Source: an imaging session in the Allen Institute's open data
# The picture on the screen sets a common level for half the interneurons in a patch of visual cortex

A mouse runs on a disc and watches one photograph flash over and over. In the upper layers of its primary visual cortex, about half the inhibitory neurons barely ripple with each flash. Judged by their flash responses, they care little about what is shown.

Over tens of seconds they look very different. One photograph holds them high for as long as it keeps repeating, another holds them low, and nearly all of them agree on which is which. The difference between those two pictures approaches the cells' response to a missing picture, the event for which such cells are best known. Yet it has no detectable bearing on whether the mouse succeeds at its task.

## The circuit and the experiment

Cortical inhibition comes from several families of interneurons. From other work, parvalbumin (PV) cells inhibit the bodies of excitatory neurons and somatostatin (SST) cells inhibit their dendrites. VIP cells, named for vasoactive intestinal peptide, are concentrated in the upper layers. They inhibit SST cells and are inhibited by them in return.

In this four-month-old female mouse, the calcium indicator jGCaMP8s was targeted to all inhibitory neurons. Eight planes, each 400 µm square and lying 45 to 330 µm deep, were imaged about 11 times a second. They held 398 well-measured cells, with those visible in two planes counted once. No molecular labels were available, so every family name given to these cells is an inference. Activity is expressed as ΔF/F, the percentage by which a cell's fluorescence exceeds its baseline.

For an hour, one of eight natural photographs, the protocol's familiar training set, appeared for 250 ms every 750 ms. After a series of repeats, typically lasting 14 s, the picture changed, and a lick within 750 ms earned water. On 179 occasions a flash was left out. Five minutes of grey screen came before and after the task, and a short film, shown ten times, ended the session.

The mouse caught 115 of 175 changes (66%) and licked at 17% of comparable repeats (and on 7 of 25 formal no-change trials). It ran for 85% of the hour and braked to lick. The fastest visual responses began 40 to 50 ms after picture onset, as expected if screen and microscope were aligned.

## Upper-layer interneurons rise whenever the pictures stop

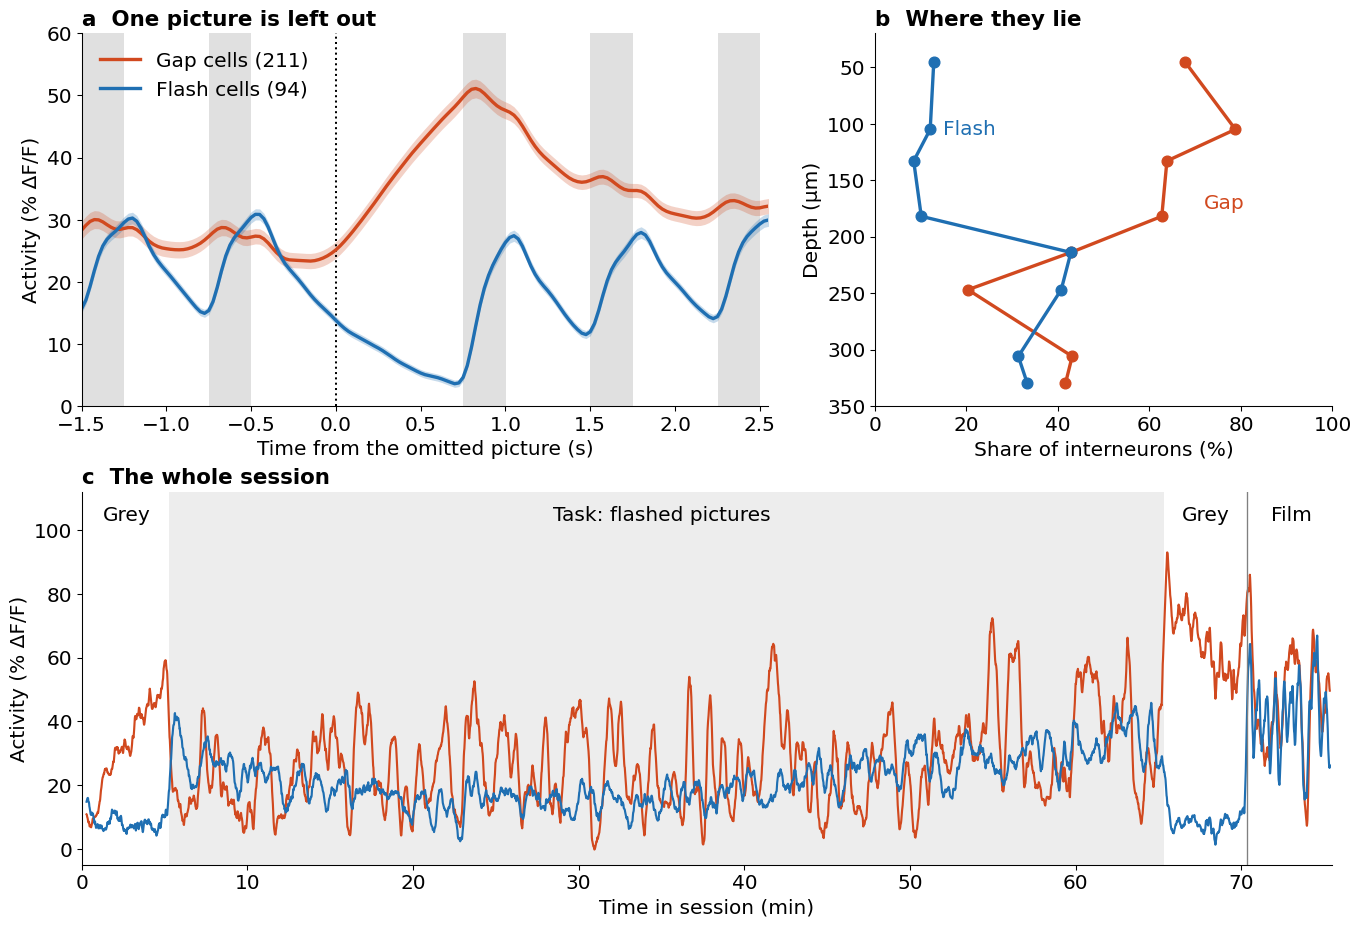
Omissions divided the population (panel a; grey bars mark pictures). When a flash was left out, 211 cells (53%) rose and 94 (24%) fell, each reliably and by at least a fifth of its standard deviation. Ordinary flashes treated as omissions picked out fewer than one cell on average. I call the risers **gap cells**. I call the fallers **flash cells**, because 93 of the 94 were driven by the pictures. The two groups are the ends of a continuum.

Above 200 µm, gap cells made up 69% of interneurons and flash cells 11%. Below that depth, the shares were 36% and 37% (panel b). The microscope imaged these two depth ranges with different beams, which may sharpen the step.

Gap cells began climbing about 0.16 s before the missing picture was due, as they did before ordinary flashes. With nothing to interrupt them, they went from 23% to 51% ΔF/F and turned down about 70 ms after the next picture arrived. The rise was just as large when the mouse ran steadily without licking.

A blank screen raised the same cells for minutes (panel c; the climb at the very start is mostly the baseline estimate settling). With the mouse running in both conditions, 177 of the 211 were more active on the grey screen than in the adjoining minutes of the task. They fell from 35% on the first grey screen to 18% in the first five minutes of the task. Having drifted up to 38% by the last five, they rose to 66% on the grey screen that followed.

VIP cells are known to be suppressed by familiar pictures and to ramp through omissions (Garrett and colleagues, eLife, 2020). Many gap cells are therefore probably VIP cells, though they are so numerous that other superficial types are likely included. The simplest mechanism is release: each picture knocks them down, and they recover until the next one comes. The ramp did steepen around the time the picture was due, so an added expectation signal remains possible.

## Each picture holds the gap cells at its own level

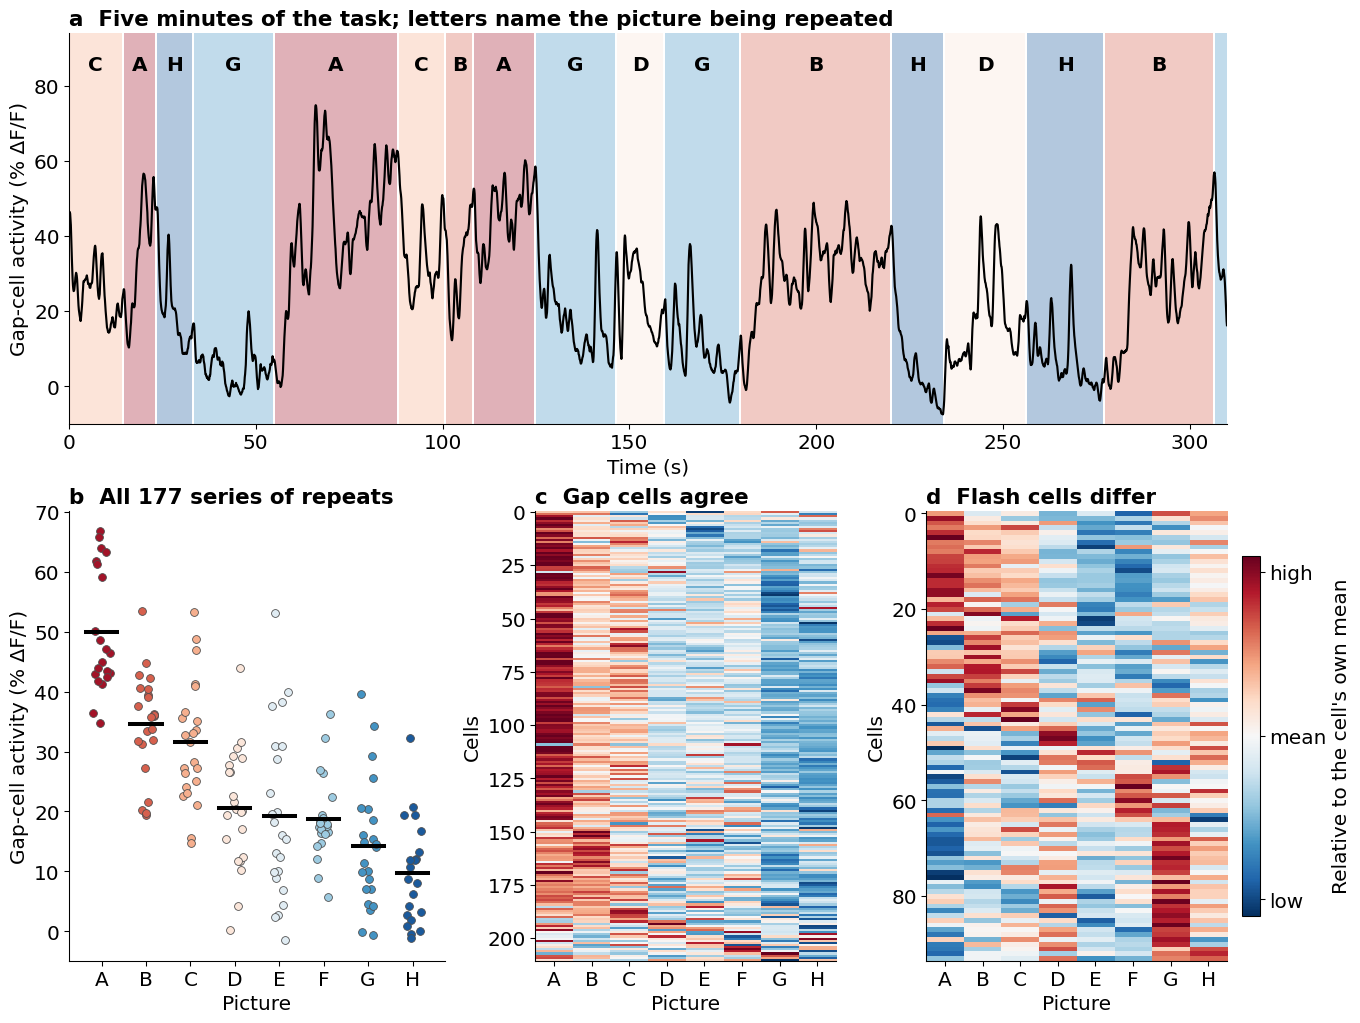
The large slow swings in gap-cell activity look like changes in arousal, but they line up with the pictures (panel a). I have lettered the pictures A to H by their effect. From the seventh flash of a series onward, gap cells averaged 50% ΔF/F under picture A and 10% under picture H. All 21 series of A lay above all 21 series of H (panel b).

That 40-point range dwarfs the ripple of a few points around each flash. It also exceeds the 28-point omission ramp, but calcium has far longer to accumulate during a series. In firing estimated from the fluorescence, the difference between A and H was about two-thirds of the response to an omission.

Picture identity explained 60% of the variation among 177 series, against about 4% with the labels shifted in time. Flash by flash, in held-out stretches of the session, it predicted 30% of the variance in gap-cell activity. Running, licking and reward together predicted 12%, and omissions 5%.

The cells were strikingly alike. Picture A was the best of the eight for 153 of the 211, including over 80% of those above 200 µm and about half of those below. In all, 204 were more active under A than under H. Across separate halves of the data, the picture preferences of two different gap cells typically correlated at 0.66 (panel c). For two flash cells the figure was 0.02 (panel d). This was not because flash cells were noisy. Each reproduced its own preferences at about 0.9, as gap cells did. Flash cells simply favoured different pictures.

The ordinary explanations do not account for the level:

- **Running.** At similar speeds and with no licking, A and H gave 54% and 12%.
- **Drift.** The eight levels in the first and second half-hours correlated at 0.94.
- **Stray light.** The surrounding mesh of inhibitory axons and dendrites, the neuropil, showed the same pattern. But it was only 8% brighter under A than under H, whereas the uncorrected cell bodies were 24% brighter.
- **Brain movement.** Of 28 cells seen in two planes at once, 27 showed the same direction of effect in both.

Other work shows that VIP cells prefer weak stimuli and are suppressed by high contrast (Millman and colleagues, eLife, 2020). My guess is that the gap cells share an input that pools over this patch of visual field, and that picture A happens to put little suppressive contrast there. Their level would then be an inverse gauge of local stimulus strength. The photographs were not available to test this. Nor was the pupil, so an effect of particular pictures on pupil size or gaze is not excluded.

## The shared level is probably renewed by each flash, and a film does not reproduce it

The level persists through the grey between flashes, and it looks like a slow memory. After a change, gap-cell fluorescence took about 3 s to get halfway to the new picture's pattern, against about 1 s in flash cells.

Much of that delay is probably the sluggishness of calcium, together with the pause for drinking. On missed changes, with calcium decay mathematically removed, gap cells reached roughly 45 to 90% of the new pattern within the first flash cycle, depending on the decay assumed, and most of the old picture's influence had gone. Each flash may largely set the cells' firing afresh, with calcium smoothing the result into a plateau, though a slower component is not excluded.

The film gave a result against any simple gauge. Gap cells were quite active during it, at 47% on average, and followed it fairly reliably, but they no longer agreed on which scenes they preferred. Averaged over showings, the time courses of two gap cells typically correlated at 0.02, or 0.09 allowing for running. Now it was the flash cells that agreed, at 0.43. From moment to moment, gap cells still rose and fell together, correlating at 0.36, much as in the task.

Gap cells thus share their fluctuations more generally than their preferences. Familiar still pictures may engage a common suppression, while moving scenes expose each cell's own excitatory inputs. The film also differed in having no gaps and no task, and this session cannot say which difference mattered.

## A small group of flash cells moves against the gap cells

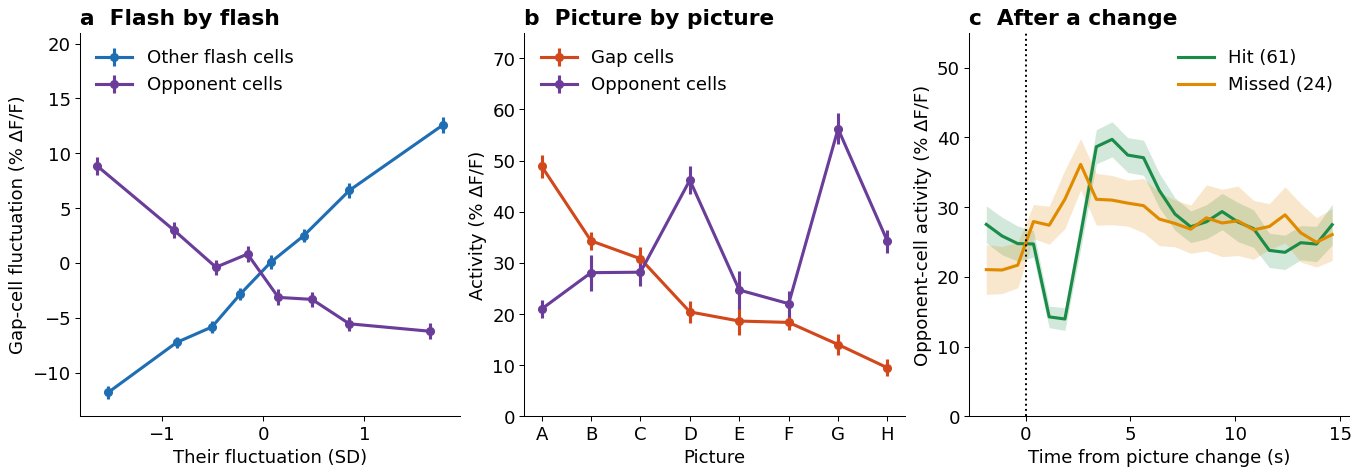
If gap cells are suppressed by pictures, some neighbours may be doing the suppressing. Most flash cells are poor candidates. With picture and behaviour accounted for, 70 of them fluctuated together with the gap cells from flash to flash, correlating as a group at +0.67.

The other 24, only 6% of all the interneurons, went the opposite way. These **opponent cells** were identified late in each series and then tested on the early flashes. There, 23 of them kept their sign, and the group correlated with the gap cells at −0.34 (panel a). They lay scattered from the top plane to the bottom.

Opponent cells also had a distinctive response to change. Their first reaction to a new picture was only about 15% larger than to a repeat, compared with about 70% in the other flash cells. What followed depended on the mouse (panel c). After a hit they dipped while it drank, overshot to 39% ΔF/F at 3 to 5 s, and settled to 26% by 10 to 15 s. After a miss they peaked earlier and lower, and declined over that same interval by only 4 points, with a standard error of about 3. Much of their late swell may therefore be a rebound from the pause for drinking.

Being driven by pictures and opposed to VIP-like cells would suit SST cells. That family is known to be divided: some SST cells follow the surrounding network, while others go their own way (Knoblich and colleagues, Nature Communications, 2019).

Two results limit this reading. First, opponent cells mirrored the picture ranking only loosely (panel b). They were weakest under A, at 21%, and strongest under G, at 56%. Yet under H, which suppressed gap cells most, they reached only 34%. Second, the negative correlation depends on subtracting neuropil light. Without that correction it was +0.17, against +0.81 for the other flash cells. These cells clearly stand apart, but they cannot be the whole explanation for the gap cells' level, and correlation does not show that they inhibit them.

## Interneurons register the change whether or not the mouse acts

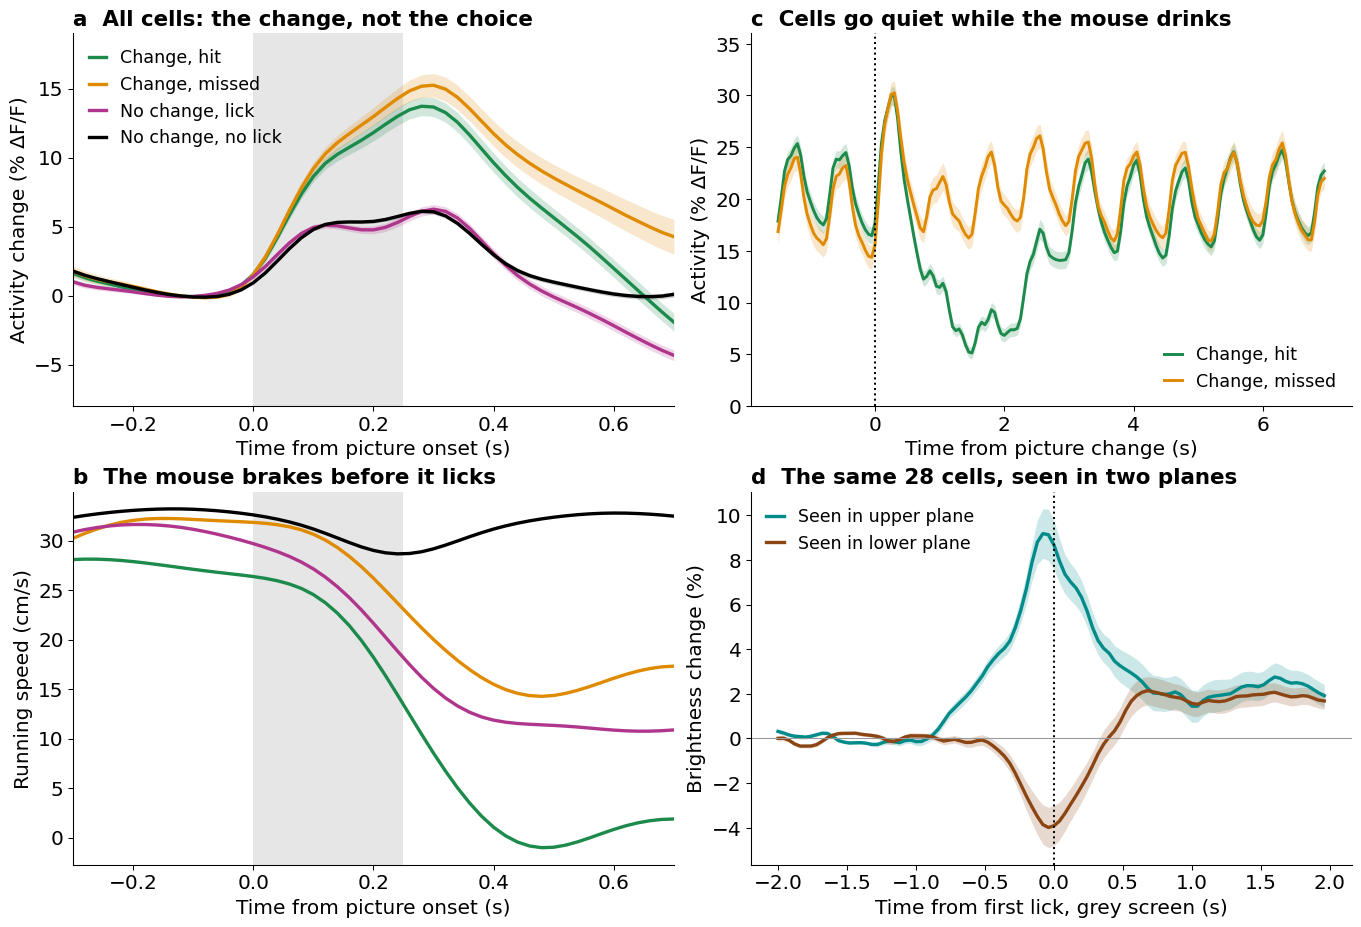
A new picture stood out at once. Within the first 150 ms, the population rose by 9.2 points of ΔF/F, against 5.2 for the preceding repeat. In all, 155 cells responded reliably more to the change, and only one responded less. The likely mechanism is that inputs carrying the old picture have adapted, while those carrying the new one are fresh.

This early signal did not foretell the decision (panel a). It measured 9.0 points on hits and 9.3 on misses, each with a standard error of about 0.5. Many misses were merely late licks, but on the 31 with no lick for 1.5 s the signal was still 8.9. Conversely, 227 repeats that drew a mistaken lick evoked 5.3 points, against 5.1 for repeats the mouse let pass. The population gave no sign of an imagined change. Flash cells alone showed faint links to licking, but in opposite directions for correct and mistaken licks.

The gap cells' standing level did not predict success either. Its correlation with the outcome of the next change was zero once pictures, speed and time were accounted for. The mouse caught 14 of 22 changes away from picture A and 12 of 21 away from H.

The decision must nevertheless have been under way, since on hits the mouse had halved its speed by 250 ms (panel b), well before the typical first lick at 550 ms. Its errors may arise downstream, or in finer patterns of activity than these averages capture.

## Most interneurons fall quiet during drinking

Between 0.9 and 2.4 s after a hit, while the mouse all but stopped and drank, 284 cells (71%) were reliably suppressed. Mean activity halved, from 26% to 13%, although the pictures kept flashing. Gap cells and flash cells fell together.

The fall was clear in the 131 cells least affected by brain movement, which went from 21% to 8% and showed no such drop after misses (panel c). It also appeared in both views of 24 of the 28 cells seen twice.

Stopping explains part of it. Running is known to raise the activity of VIP, SST and PV cells during visual stimulation (Pakan and colleagues, eLife, 2016), and each reward withdraws that drive. Gap cells averaged 29% when the mouse ran and 14% in its rare spells of standing still without reward, though most of those came under pictures that already held them fairly low.

Drinking, however, quietened the cells more than a comparable halt did. On 12 occasions the mouse stopped as abruptly and for as long without a reward, and mean activity fell only from 25% to 20%. Likewise, the cells' usual dependence on speed predicted about 5 of the 13 points lost during drinking: half of the gap cells' fall and a quarter of the flash cells'.

The remainder goes with drinking itself, whether through the reward or the sustained licking. Reward has been reported to excite VIP cells across the cortex (Szadai and colleagues, eLife, 2022), so this direction is notable. Any such excitation here was outweighed by the suppression.

## Apparent preparation to lick is mostly the brain moving

Before spontaneous licks on the grey screen, 168 cells brightened and 137 dimmed, beginning half a second or more ahead of the tongue. They looked like two opposed populations preparing an action.

The cells seen in two planes show otherwise. In 26 of the 28, the same cell brightened in the upper plane and dimmed in the lower one, by 8% and 4% on average (panel d). A neuron cannot fire more and less at once. The tissue evidently shifts upward as the mouse brakes and reaches for the spout.

A small real signal may lie underneath, but this session does not establish any cell as preparing a lick. The same caution applies to the 73 cells that brightened during drinking, 63 of which also brightened with this movement.

## No cell was indifferent to everything

By the usual test, a rise or fall locked to the flash, 143 cells (36%) responded to none of the eight pictures by as much as a fifth of their standard deviation. Of these, 126 were gap cells. The remaining 17 all had standing levels that depended on the picture, and 16 of them followed the film. Overall, 391 of the 398 cells distinguished the pictures by their sustained level.

Truly silent cells may have escaped detection, and leftover neuropil light could contribute to the weakest effects. Even so, the apparent unresponsiveness of a third of these interneurons came largely from comparing each flash with the moment before it. For a cell whose level is set by the repeating picture, that moment already contains the response.

## What this suggests about the circuit

In this one patch of one mouse, inhibition had two components. Flash-driven cells, mostly deeper, marked each picture with preferences of their own. A mostly superficial majority rose when the screen was empty and was held down, in concert, by an amount that depended on the picture. Both subsided when the mouse drank, by more than stopping alone explains.

If the gap cells are largely VIP cells, their shared level could adjust the gain of nearby excitatory neurons, easing dendritic inhibition when local input is weak. That is a guess, since no excitatory neurons were recorded. It predicts that a neighbouring patch of cortex, viewing a different part of the same photographs, would have gap cells that agree just as firmly on a different ranking.

